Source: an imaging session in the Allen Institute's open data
# The synapses of one visual neuron slide in time together, as if tracking the eye

Show a mouse the same drifting stripes twice, and the excitatory synapses on one cortical neuron may deliver nearly the same rhythm a tenth of a second earlier or later. In the neuron described here, that looseness was shared across the sampled dendrites. Separate branches moved early or late together, typically agreeing to within 9 ms. The looseness nearly vanished when the stripes drifted along one particular axis. The simplest explanation is that the synapses were keeping good time with the image on the retina, and that the eye had moved.

The same neuron posed a second puzzle. Its cell body strongly preferred one direction of motion, although three other directions brought the sampled dendrites about as much glutamate.

## The neuron and the experiment

An excitatory neuron in layer 2/3 of primary visual cortex collects thousands of excitatory synapses, from layer 4, from its neighbours, from the thalamus and from other cortical areas. Each can release glutamate when its own parent cell fires. Watching many of them alongside the cell body shows what the neuron is told and what it passes on.

This cell lay about 195 µm deep in the left visual cortex of a 16-week-old wild-type male mouse, head-fixed on a running disc. It was presumably a pyramidal neuron. A fast green sensor, iGluSnFR4f, reported glutamate arriving at its dendrites, possibly including some spill from synapses on other cells. A red sensor, RCaMP3, reported calcium in its cell body, an indirect sign of firing. Two planes, 173 and 194 µm deep, were imaged at once. They held 310 usable glutamate sites on 11 stretches of dendrite, about 240 µm in all. Close sites can share a synapse, and 135 remain if only sites at least 2 µm apart are counted.

For about 20 minutes the mouse viewed full-field gratings drifting in eight directions, mixed with blanks. The stripes repeated every 25° of visual angle and passed any point twice a second. Each grating lasted 2 s, with 1 s of grey between. The upper plane yielded 38 repeats of each direction, and the lower plane, with the cell body, 33. Response sizes below are percentage changes in fluorescence. Neither eye position nor running speed was available, but a rhythmic tremor of the brain, taken here to mean running, accompanied 73% of presentations. Every measurement comes from this one cell in one mouse.

## The inputs share a delay that behaves like gaze

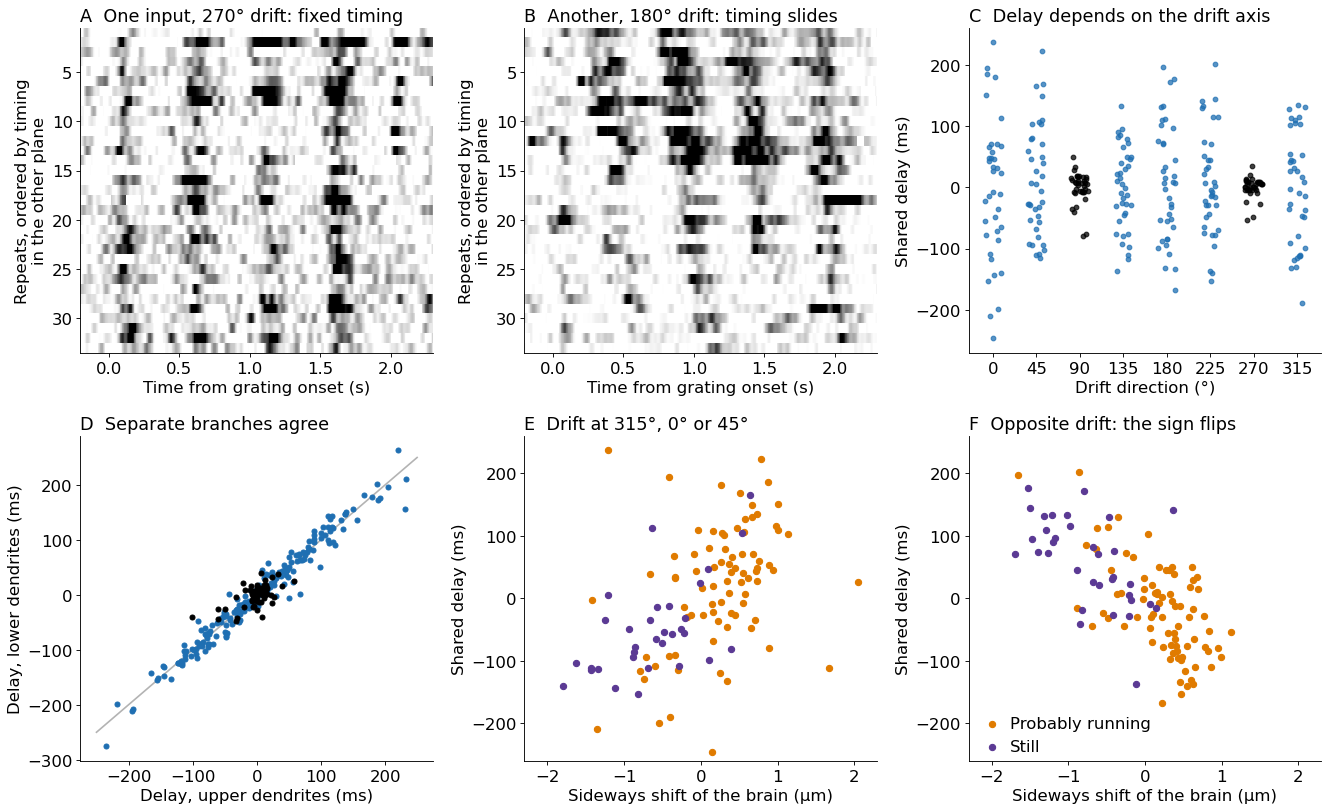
Many inputs released glutamate in pulses, one for each passing stripe. When the grating drifted at 90° or 270°, the pulses came at nearly the same moments on every repeat (panel A, with more glutamate darker). In the other directions the whole pulse train slid back and forth (panel B). The delay common to all sites had a standard deviation of 104 ms on the 0°–180° axis, 82 ms on the obliques and only 21 ms on the 90°–270° axis (panel C, with the steady axis in black).

Different branches slid together (panel D). Across 197 presentations of the six unsteady directions, the delays of the upper and lower dendrites differed by a median of 8.5 ms, and by less than 25 ms in nine cases out of ten. A faulty clock cannot explain this. Presentations whose rhythms ran early and late, by about 210 ms relative to each other, had identically timed responses to the grating's appearance: both reached half height 35 ms after the recorded onset.

A shift of gaze would do exactly this. Turning the eye along the direction of drift makes each stripe reach a receptive field sooner or later. Turning it along the length of the stripes changes nothing. An eye that wanders on one axis should therefore disturb one pair of directions fully, the obliques about 70% as much, and the remaining pair hardly at all. The two unsteady groups imply similar spreads of gaze, 5.2° and 5.8°, against about 1° on the steady axis.

Gaze also predicts a reversal, since an eye position that delays one direction must advance its opposite. The brain's own sideways displacement showed this reversal (panels E and F). It correlated with the delay at +0.61 for three neighbouring directions and at −0.67 for their three opposites, with 114 presentations in each group. Much of this reflected running, which moved the brain by about 1 µm, delayed the first group by 96 ms and advanced the second by 90 ms. The eye may therefore sit about 6° to one side while the mouse runs. A change in the speed of the visual pathway would act with the same sign on opposite directions. Only a small effect of that kind appeared: running delayed both steady directions by about 20 ms.

The delay usually held steady through a grating. In 19% of unsteady-direction presentations, however, it moved by more than 60 ms partway through. That equals a median gaze shift of 9°, a minimum because repeating stripes disguise large shifts as smaller ones. Other work shows that head-fixed mice make mainly horizontal saccades of about 12° (Meyer and colleagues, 2020, PMC7284311). The jumps could be such saccades, provided the 0°–180° axis was horizontal, which the records do not state.

One prediction only half succeeded. If the eye stays put between gratings, the delay ending one should predict the delay starting the next. It did when the drift reversed, with the expected negative correlation of −0.54. It did not when the drift continued the same general way, where the correlation was 0.07. Gaze remains an inference, though a well-supported one.

## Single inputs follow the stripes, but their rhythms largely cancel

The sliding hides how faithfully the inputs follow the stripes. On the 0°–180° axis, only 17% of their above-noise power at the stripe frequency repeated at a fixed time from one presentation to the next. Once the delay seen on the other plane's dendrites was allowed for, 61% repeated. The steady axis gave 67% either way. At 0°, the number of sites demonstrably locked to the stripes rose from 16 to 92. In all, 272 of the 310 sites followed the cycle in at least one direction.

Most of the apparent difference in reliability between directions was thus a single shared variable. A preprint on marmosets reaches a related conclusion with measured eye movements, which explained nearly all the shared variability of foveal visual cortex (PMC13738441). Here something similar is visible among the synapses of one cell.

The inputs did not pulse in unison, however. Each had its own place in the cycle. At 225°, the cell body's favourite direction, the average site oscillated with an amplitude of 9.1%, while the pooled signal oscillated by only 0.8%. Many rhythmic inputs added up to an almost steady drive. Cancellation was less complete at 90°, 270° and 315°, which left ripples of 1.4% to 1.8%. At 225° the cell body kept a weak trace of the rhythm, which grew from 0.8% to 2.1% when the dendrites' delay was taken into account, more than shuffled delays produced.

The probable cause is that the presynaptic cells have receptive fields in different positions, so a stripe reaches them at different times. Pooling such cells is the classic recipe for a response that tolerates changes in stripe position. A neuron built this way would keep its average drive when the eye shifts.

## The cell body is far more selective than its summed input

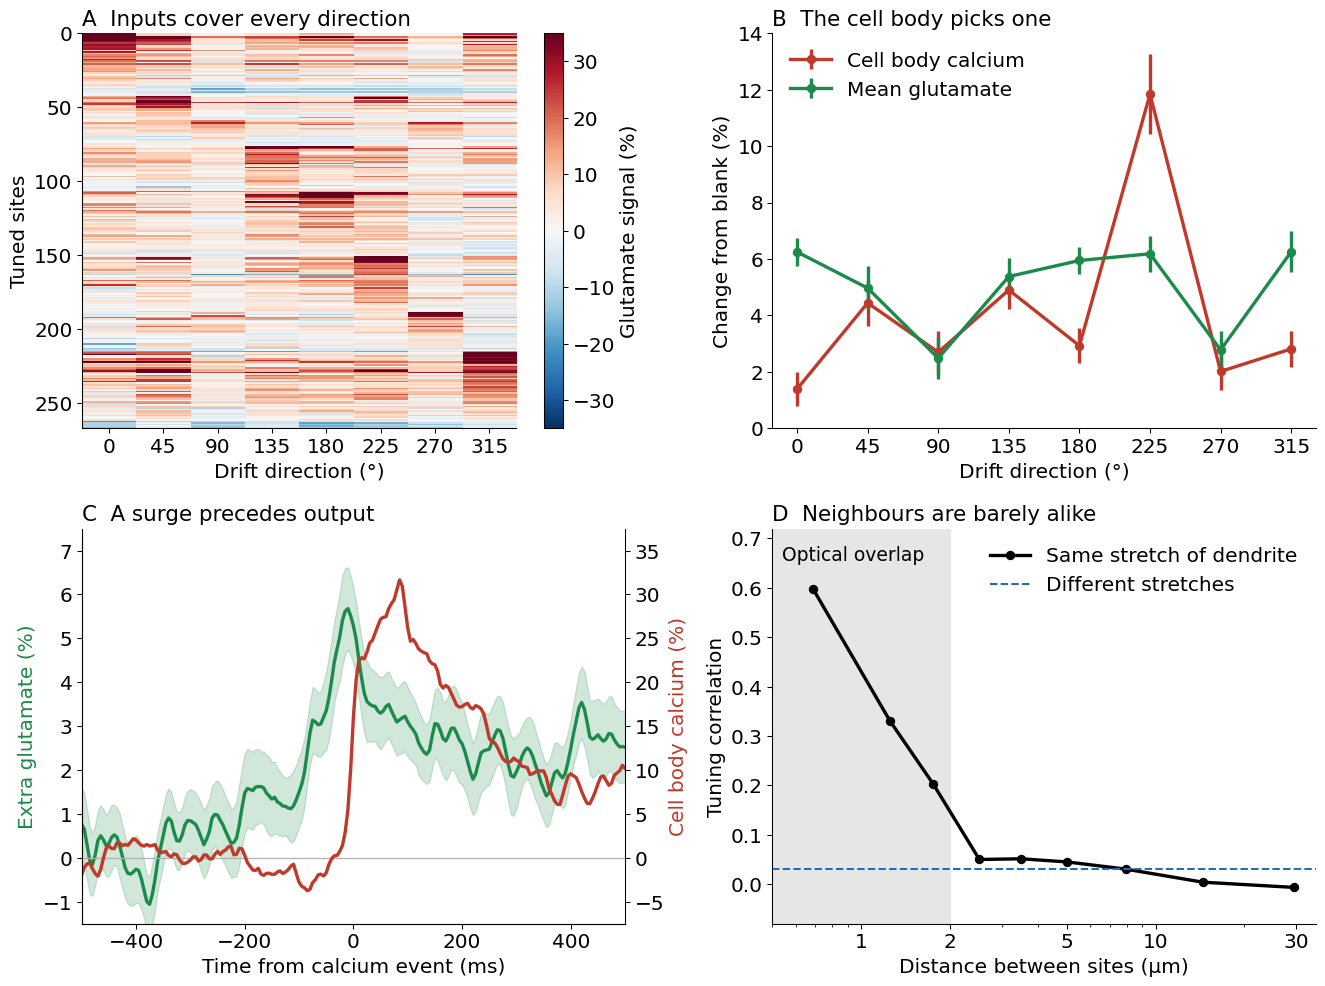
Individual inputs were selective. At 267 sites (86%), the response depended on direction more than shuffled trials allow, and every direction had its advocates (panel A, ordered on half the repeats and displayed on the other half). Among 160 strongly driven sites, 56% responded less than half as much to the opposite direction as to their best. Their tuning curves were stable, with a median correlation of 0.89 between the first and second halves of the session.

The cell body preferred 225° (panel B). Its calcium signal rose 11.8% above the blank level there, 4.4% for the opposite direction, and between 1.4% and 4.9% for the rest, with stray screen light supplying about 1.5 points of each. The favourite won in 19 of 33 repeats. Mean glutamate rose 6.2% at 225°, but also 6.2% at 0°, 6.3% at 315° and 5.9% at 180°. The 0° grating delivered as much glutamate as the favourite and drew the cell body's weakest response.

Relative to the other seven directions, 225° was favoured 3.9-fold in the output (95% interval 2.7 to 5.9) and 1.3-fold in the input (1.0 to 1.6). A head count hinted at a bias, with 19% of tuned sites preferring 225° against 12.5% expected by chance, but 0° and 315° had about as many. The clearest feature of the summed input lay elsewhere: the steady 90°–270° axis supplied only about half as much glutamate as the other directions, for reasons this session does not reveal.

Mixed preferences on the dendrites of a tuned neuron are well known (Jia and colleagues, 2010, Nature). Here the summed input had no clear winner, but the sample could hide a modest one. Counting only well-separated sites put 225° narrowly first, at 6.5% against 6.1% for the runner-up. The stretches also differed enough to leave the gap between 225° and 0° uncertain by 2.4 points either way. The firing threshold and the nonlinear calcium signal could magnify a small lead across the whole tree. Alternatively, synapses preferring 225° may carry more receptors, which a glutamate sensor cannot see, or inhibition may be weaker for that direction. Synchrony with the stripes is an unlikely explanation, because the pooled rhythm was weaker at 225° than at 315°.

## Output tends to follow widespread surges

Summed glutamate also rose just before the cell became active. The cell body produced 61 abrupt calcium rises, 24 of them during the 225° grating. Some may be noise or motion, since 17 equally abrupt falls occurred. In the 100 ms before the rises, glutamate averaged 3.7 percentage points higher than at the same moment of the same stimulus on other repeats. The excess peaked about 10 ms before the calcium step, and about 2 points lingered for half a second (panel C). For comparison, a whole grating raised the signal by about 5 points. A surge was no guarantee of output, however. Fluctuations this large came about once a second, and only 3% brought a detectable calcium rise.

The average surge was broad. It was equally large in both planes, and 76% of sites leaned upward. Inputs preferring 225° rose by 4.7 points and the rest by 3.5. From one presentation to the next, fluctuations in glutamate on the upper dendrites correlated at 0.41 with calcium in the cell body. Part of that may be optical. The correlation fell to 0.31 after allowing for brain motion, and to 0.16 after also allowing for the cell body's green brightness, a severe control that may remove real signal too. The surge remained, at 2.6 points, before the half of events with least motion.

Some surges may come from the eye. Presentations containing a timing jump carried 1.8 points more glutamate and 3.2 points more calcium than those without, and brain motion did not account for the difference. They made up 19% of unsteady-direction presentations but held 21 of the 47 calcium events in them. A reasonable guess is that a saccade jolts the image and excites many presynaptic cells at once, pushing this neuron over threshold. The reverse is also possible, since a surge could itself disturb the apparent timing.

## Neighbouring synapses are barely alike

Dendrites can amplify similar inputs that sit together, so clustering could have supplied the missing selectivity. These branches showed little sign of it (panel D). Tuned sites less than 1 µm apart had tuning curves correlated at 0.60, but at that range they share light and may share a synapse. Between 2 and 10 µm the correlation was 0.04, compared with 0.03 for sites on different stretches. A site compared with itself on separate repeats gave 0.73, so real similarity would have been visible.

Timing within the stripe cycle was similarly mixed beyond 2 µm. A short length of this dendrite therefore hears nearly as varied a set of voices as the whole sample. That is what would follow if axons contact the branch with little regard for their neighbours' direction preference. Clustering finer than 2 µm, or by features these gratings did not probe, remains possible.

## Some inputs report absence and endings

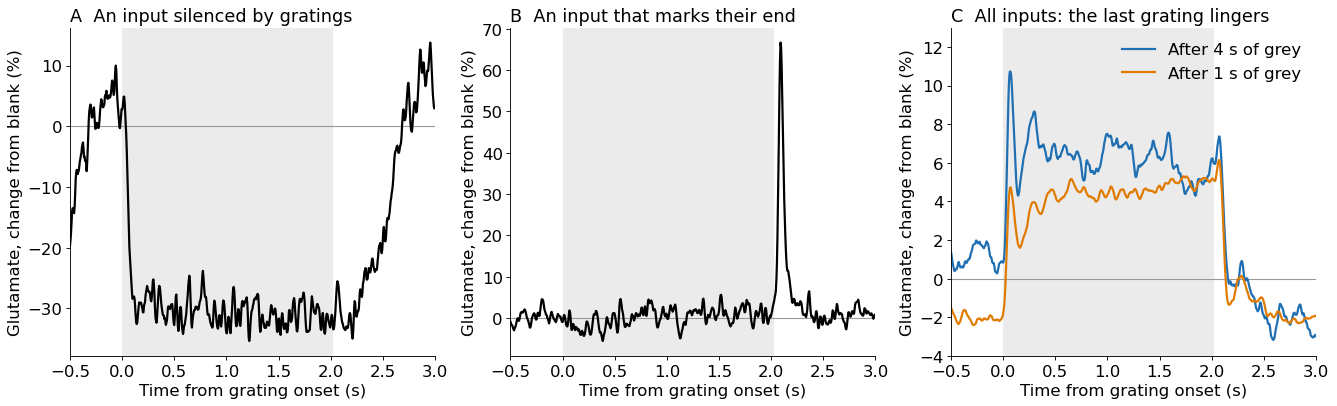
The most unusual inputs were quietest during the gratings (shaded). Twenty-two sites (7%) were suppressed below their blank level, 19 of them by all eight directions. The strongest lost about 30% of its signal (panel A). It fell halfway within 55 ms of grating onset but needed about 560 ms to recover halfway afterwards. Its parent cell was apparently active in front of an empty screen and was quickly shut down by pattern. Such suppressed-by-contrast cells are known in the retina, thalamus and cortex. Where this signal arose is unknown, but it reached a neuron that gratings excite.

Fifty-six sites (18%), spread over all 11 stretches, gave an extra pulse, often small, when the grating ended. Some did almost nothing else (panel B). Three clear examples on separate stretches peaked 64 to 74 ms after the offset, with pulses about 50 ms wide and 69% to 127% high. They responded after every direction but not after a blank. Rebound from inhibition could produce this. So could a response to dimming, because stray screen light suggests that the gratings were slightly brighter than the grey.

Both kinds persisted among well-separated sites, at 5% and 15%. Offset inputs seemed commoner in the deeper plane, but that difference was not significant once close neighbours were discounted.

## The previous grating lowers the baseline and blunts the next onset

One second of grey did not return the inputs to rest (panel C). Just before a grating, glutamate was 3.1 points lower if the previous grating had ended 1 s earlier than if a blank had stretched the pause to 4 s. The onset burst, measured from its own baseline, was also about a quarter smaller, at 5.9 points against 7.8. The sustained rise above baseline was no smaller, and the two conditions converged late in the grating. The cell body showed no detectable difference.

The synapses just used showed no particular fatigue, although back-to-back repeats of one direction were not tested. At 90 sites that allowed the comparison, the preferred grating evoked 21% after a grating that drove the site well and 23% after one that did not, a difference within chance. Recently driven sites actually stayed slightly above the others during the pause. A broad, slowly fading drop in network excitability fits better than depletion at individual terminals.

Blood flow is a rival, since gratings can dim even an activity-independent green protein in visual cortex (Yogesh and colleagues, 2025, PMC12119086). It probably does not explain everything. During blanks the glutamate signal recovered by 3.1 points, while the cell body's green fluorescence changed by 0.4 and the dendrites' red by 0.6. Sharp glutamate transients also became about 9% more frequent.

## What this cell suggests

Running went with a larger mean glutamate response, 5.5% against 3.6%, as well as with shifted timing. Yet the cell body preferred 225° in both states, and timing on the 0°–180° axis stayed loose within each, with a spread of 95 ms during running and 70 ms at rest.

This neuron receives a finely timed and thoroughly mixed description of the image, including signals that the pattern has gone. Summation smooths away most of the rhythm, and widespread surges probably help set the moments of output. The direction preference is much sharper than the amount of glutamate on these branches would suggest. The best test of the timing account would be an eye camera: the delay across the synapses should change by about 20 ms for every degree the eye turns along the direction of drift.

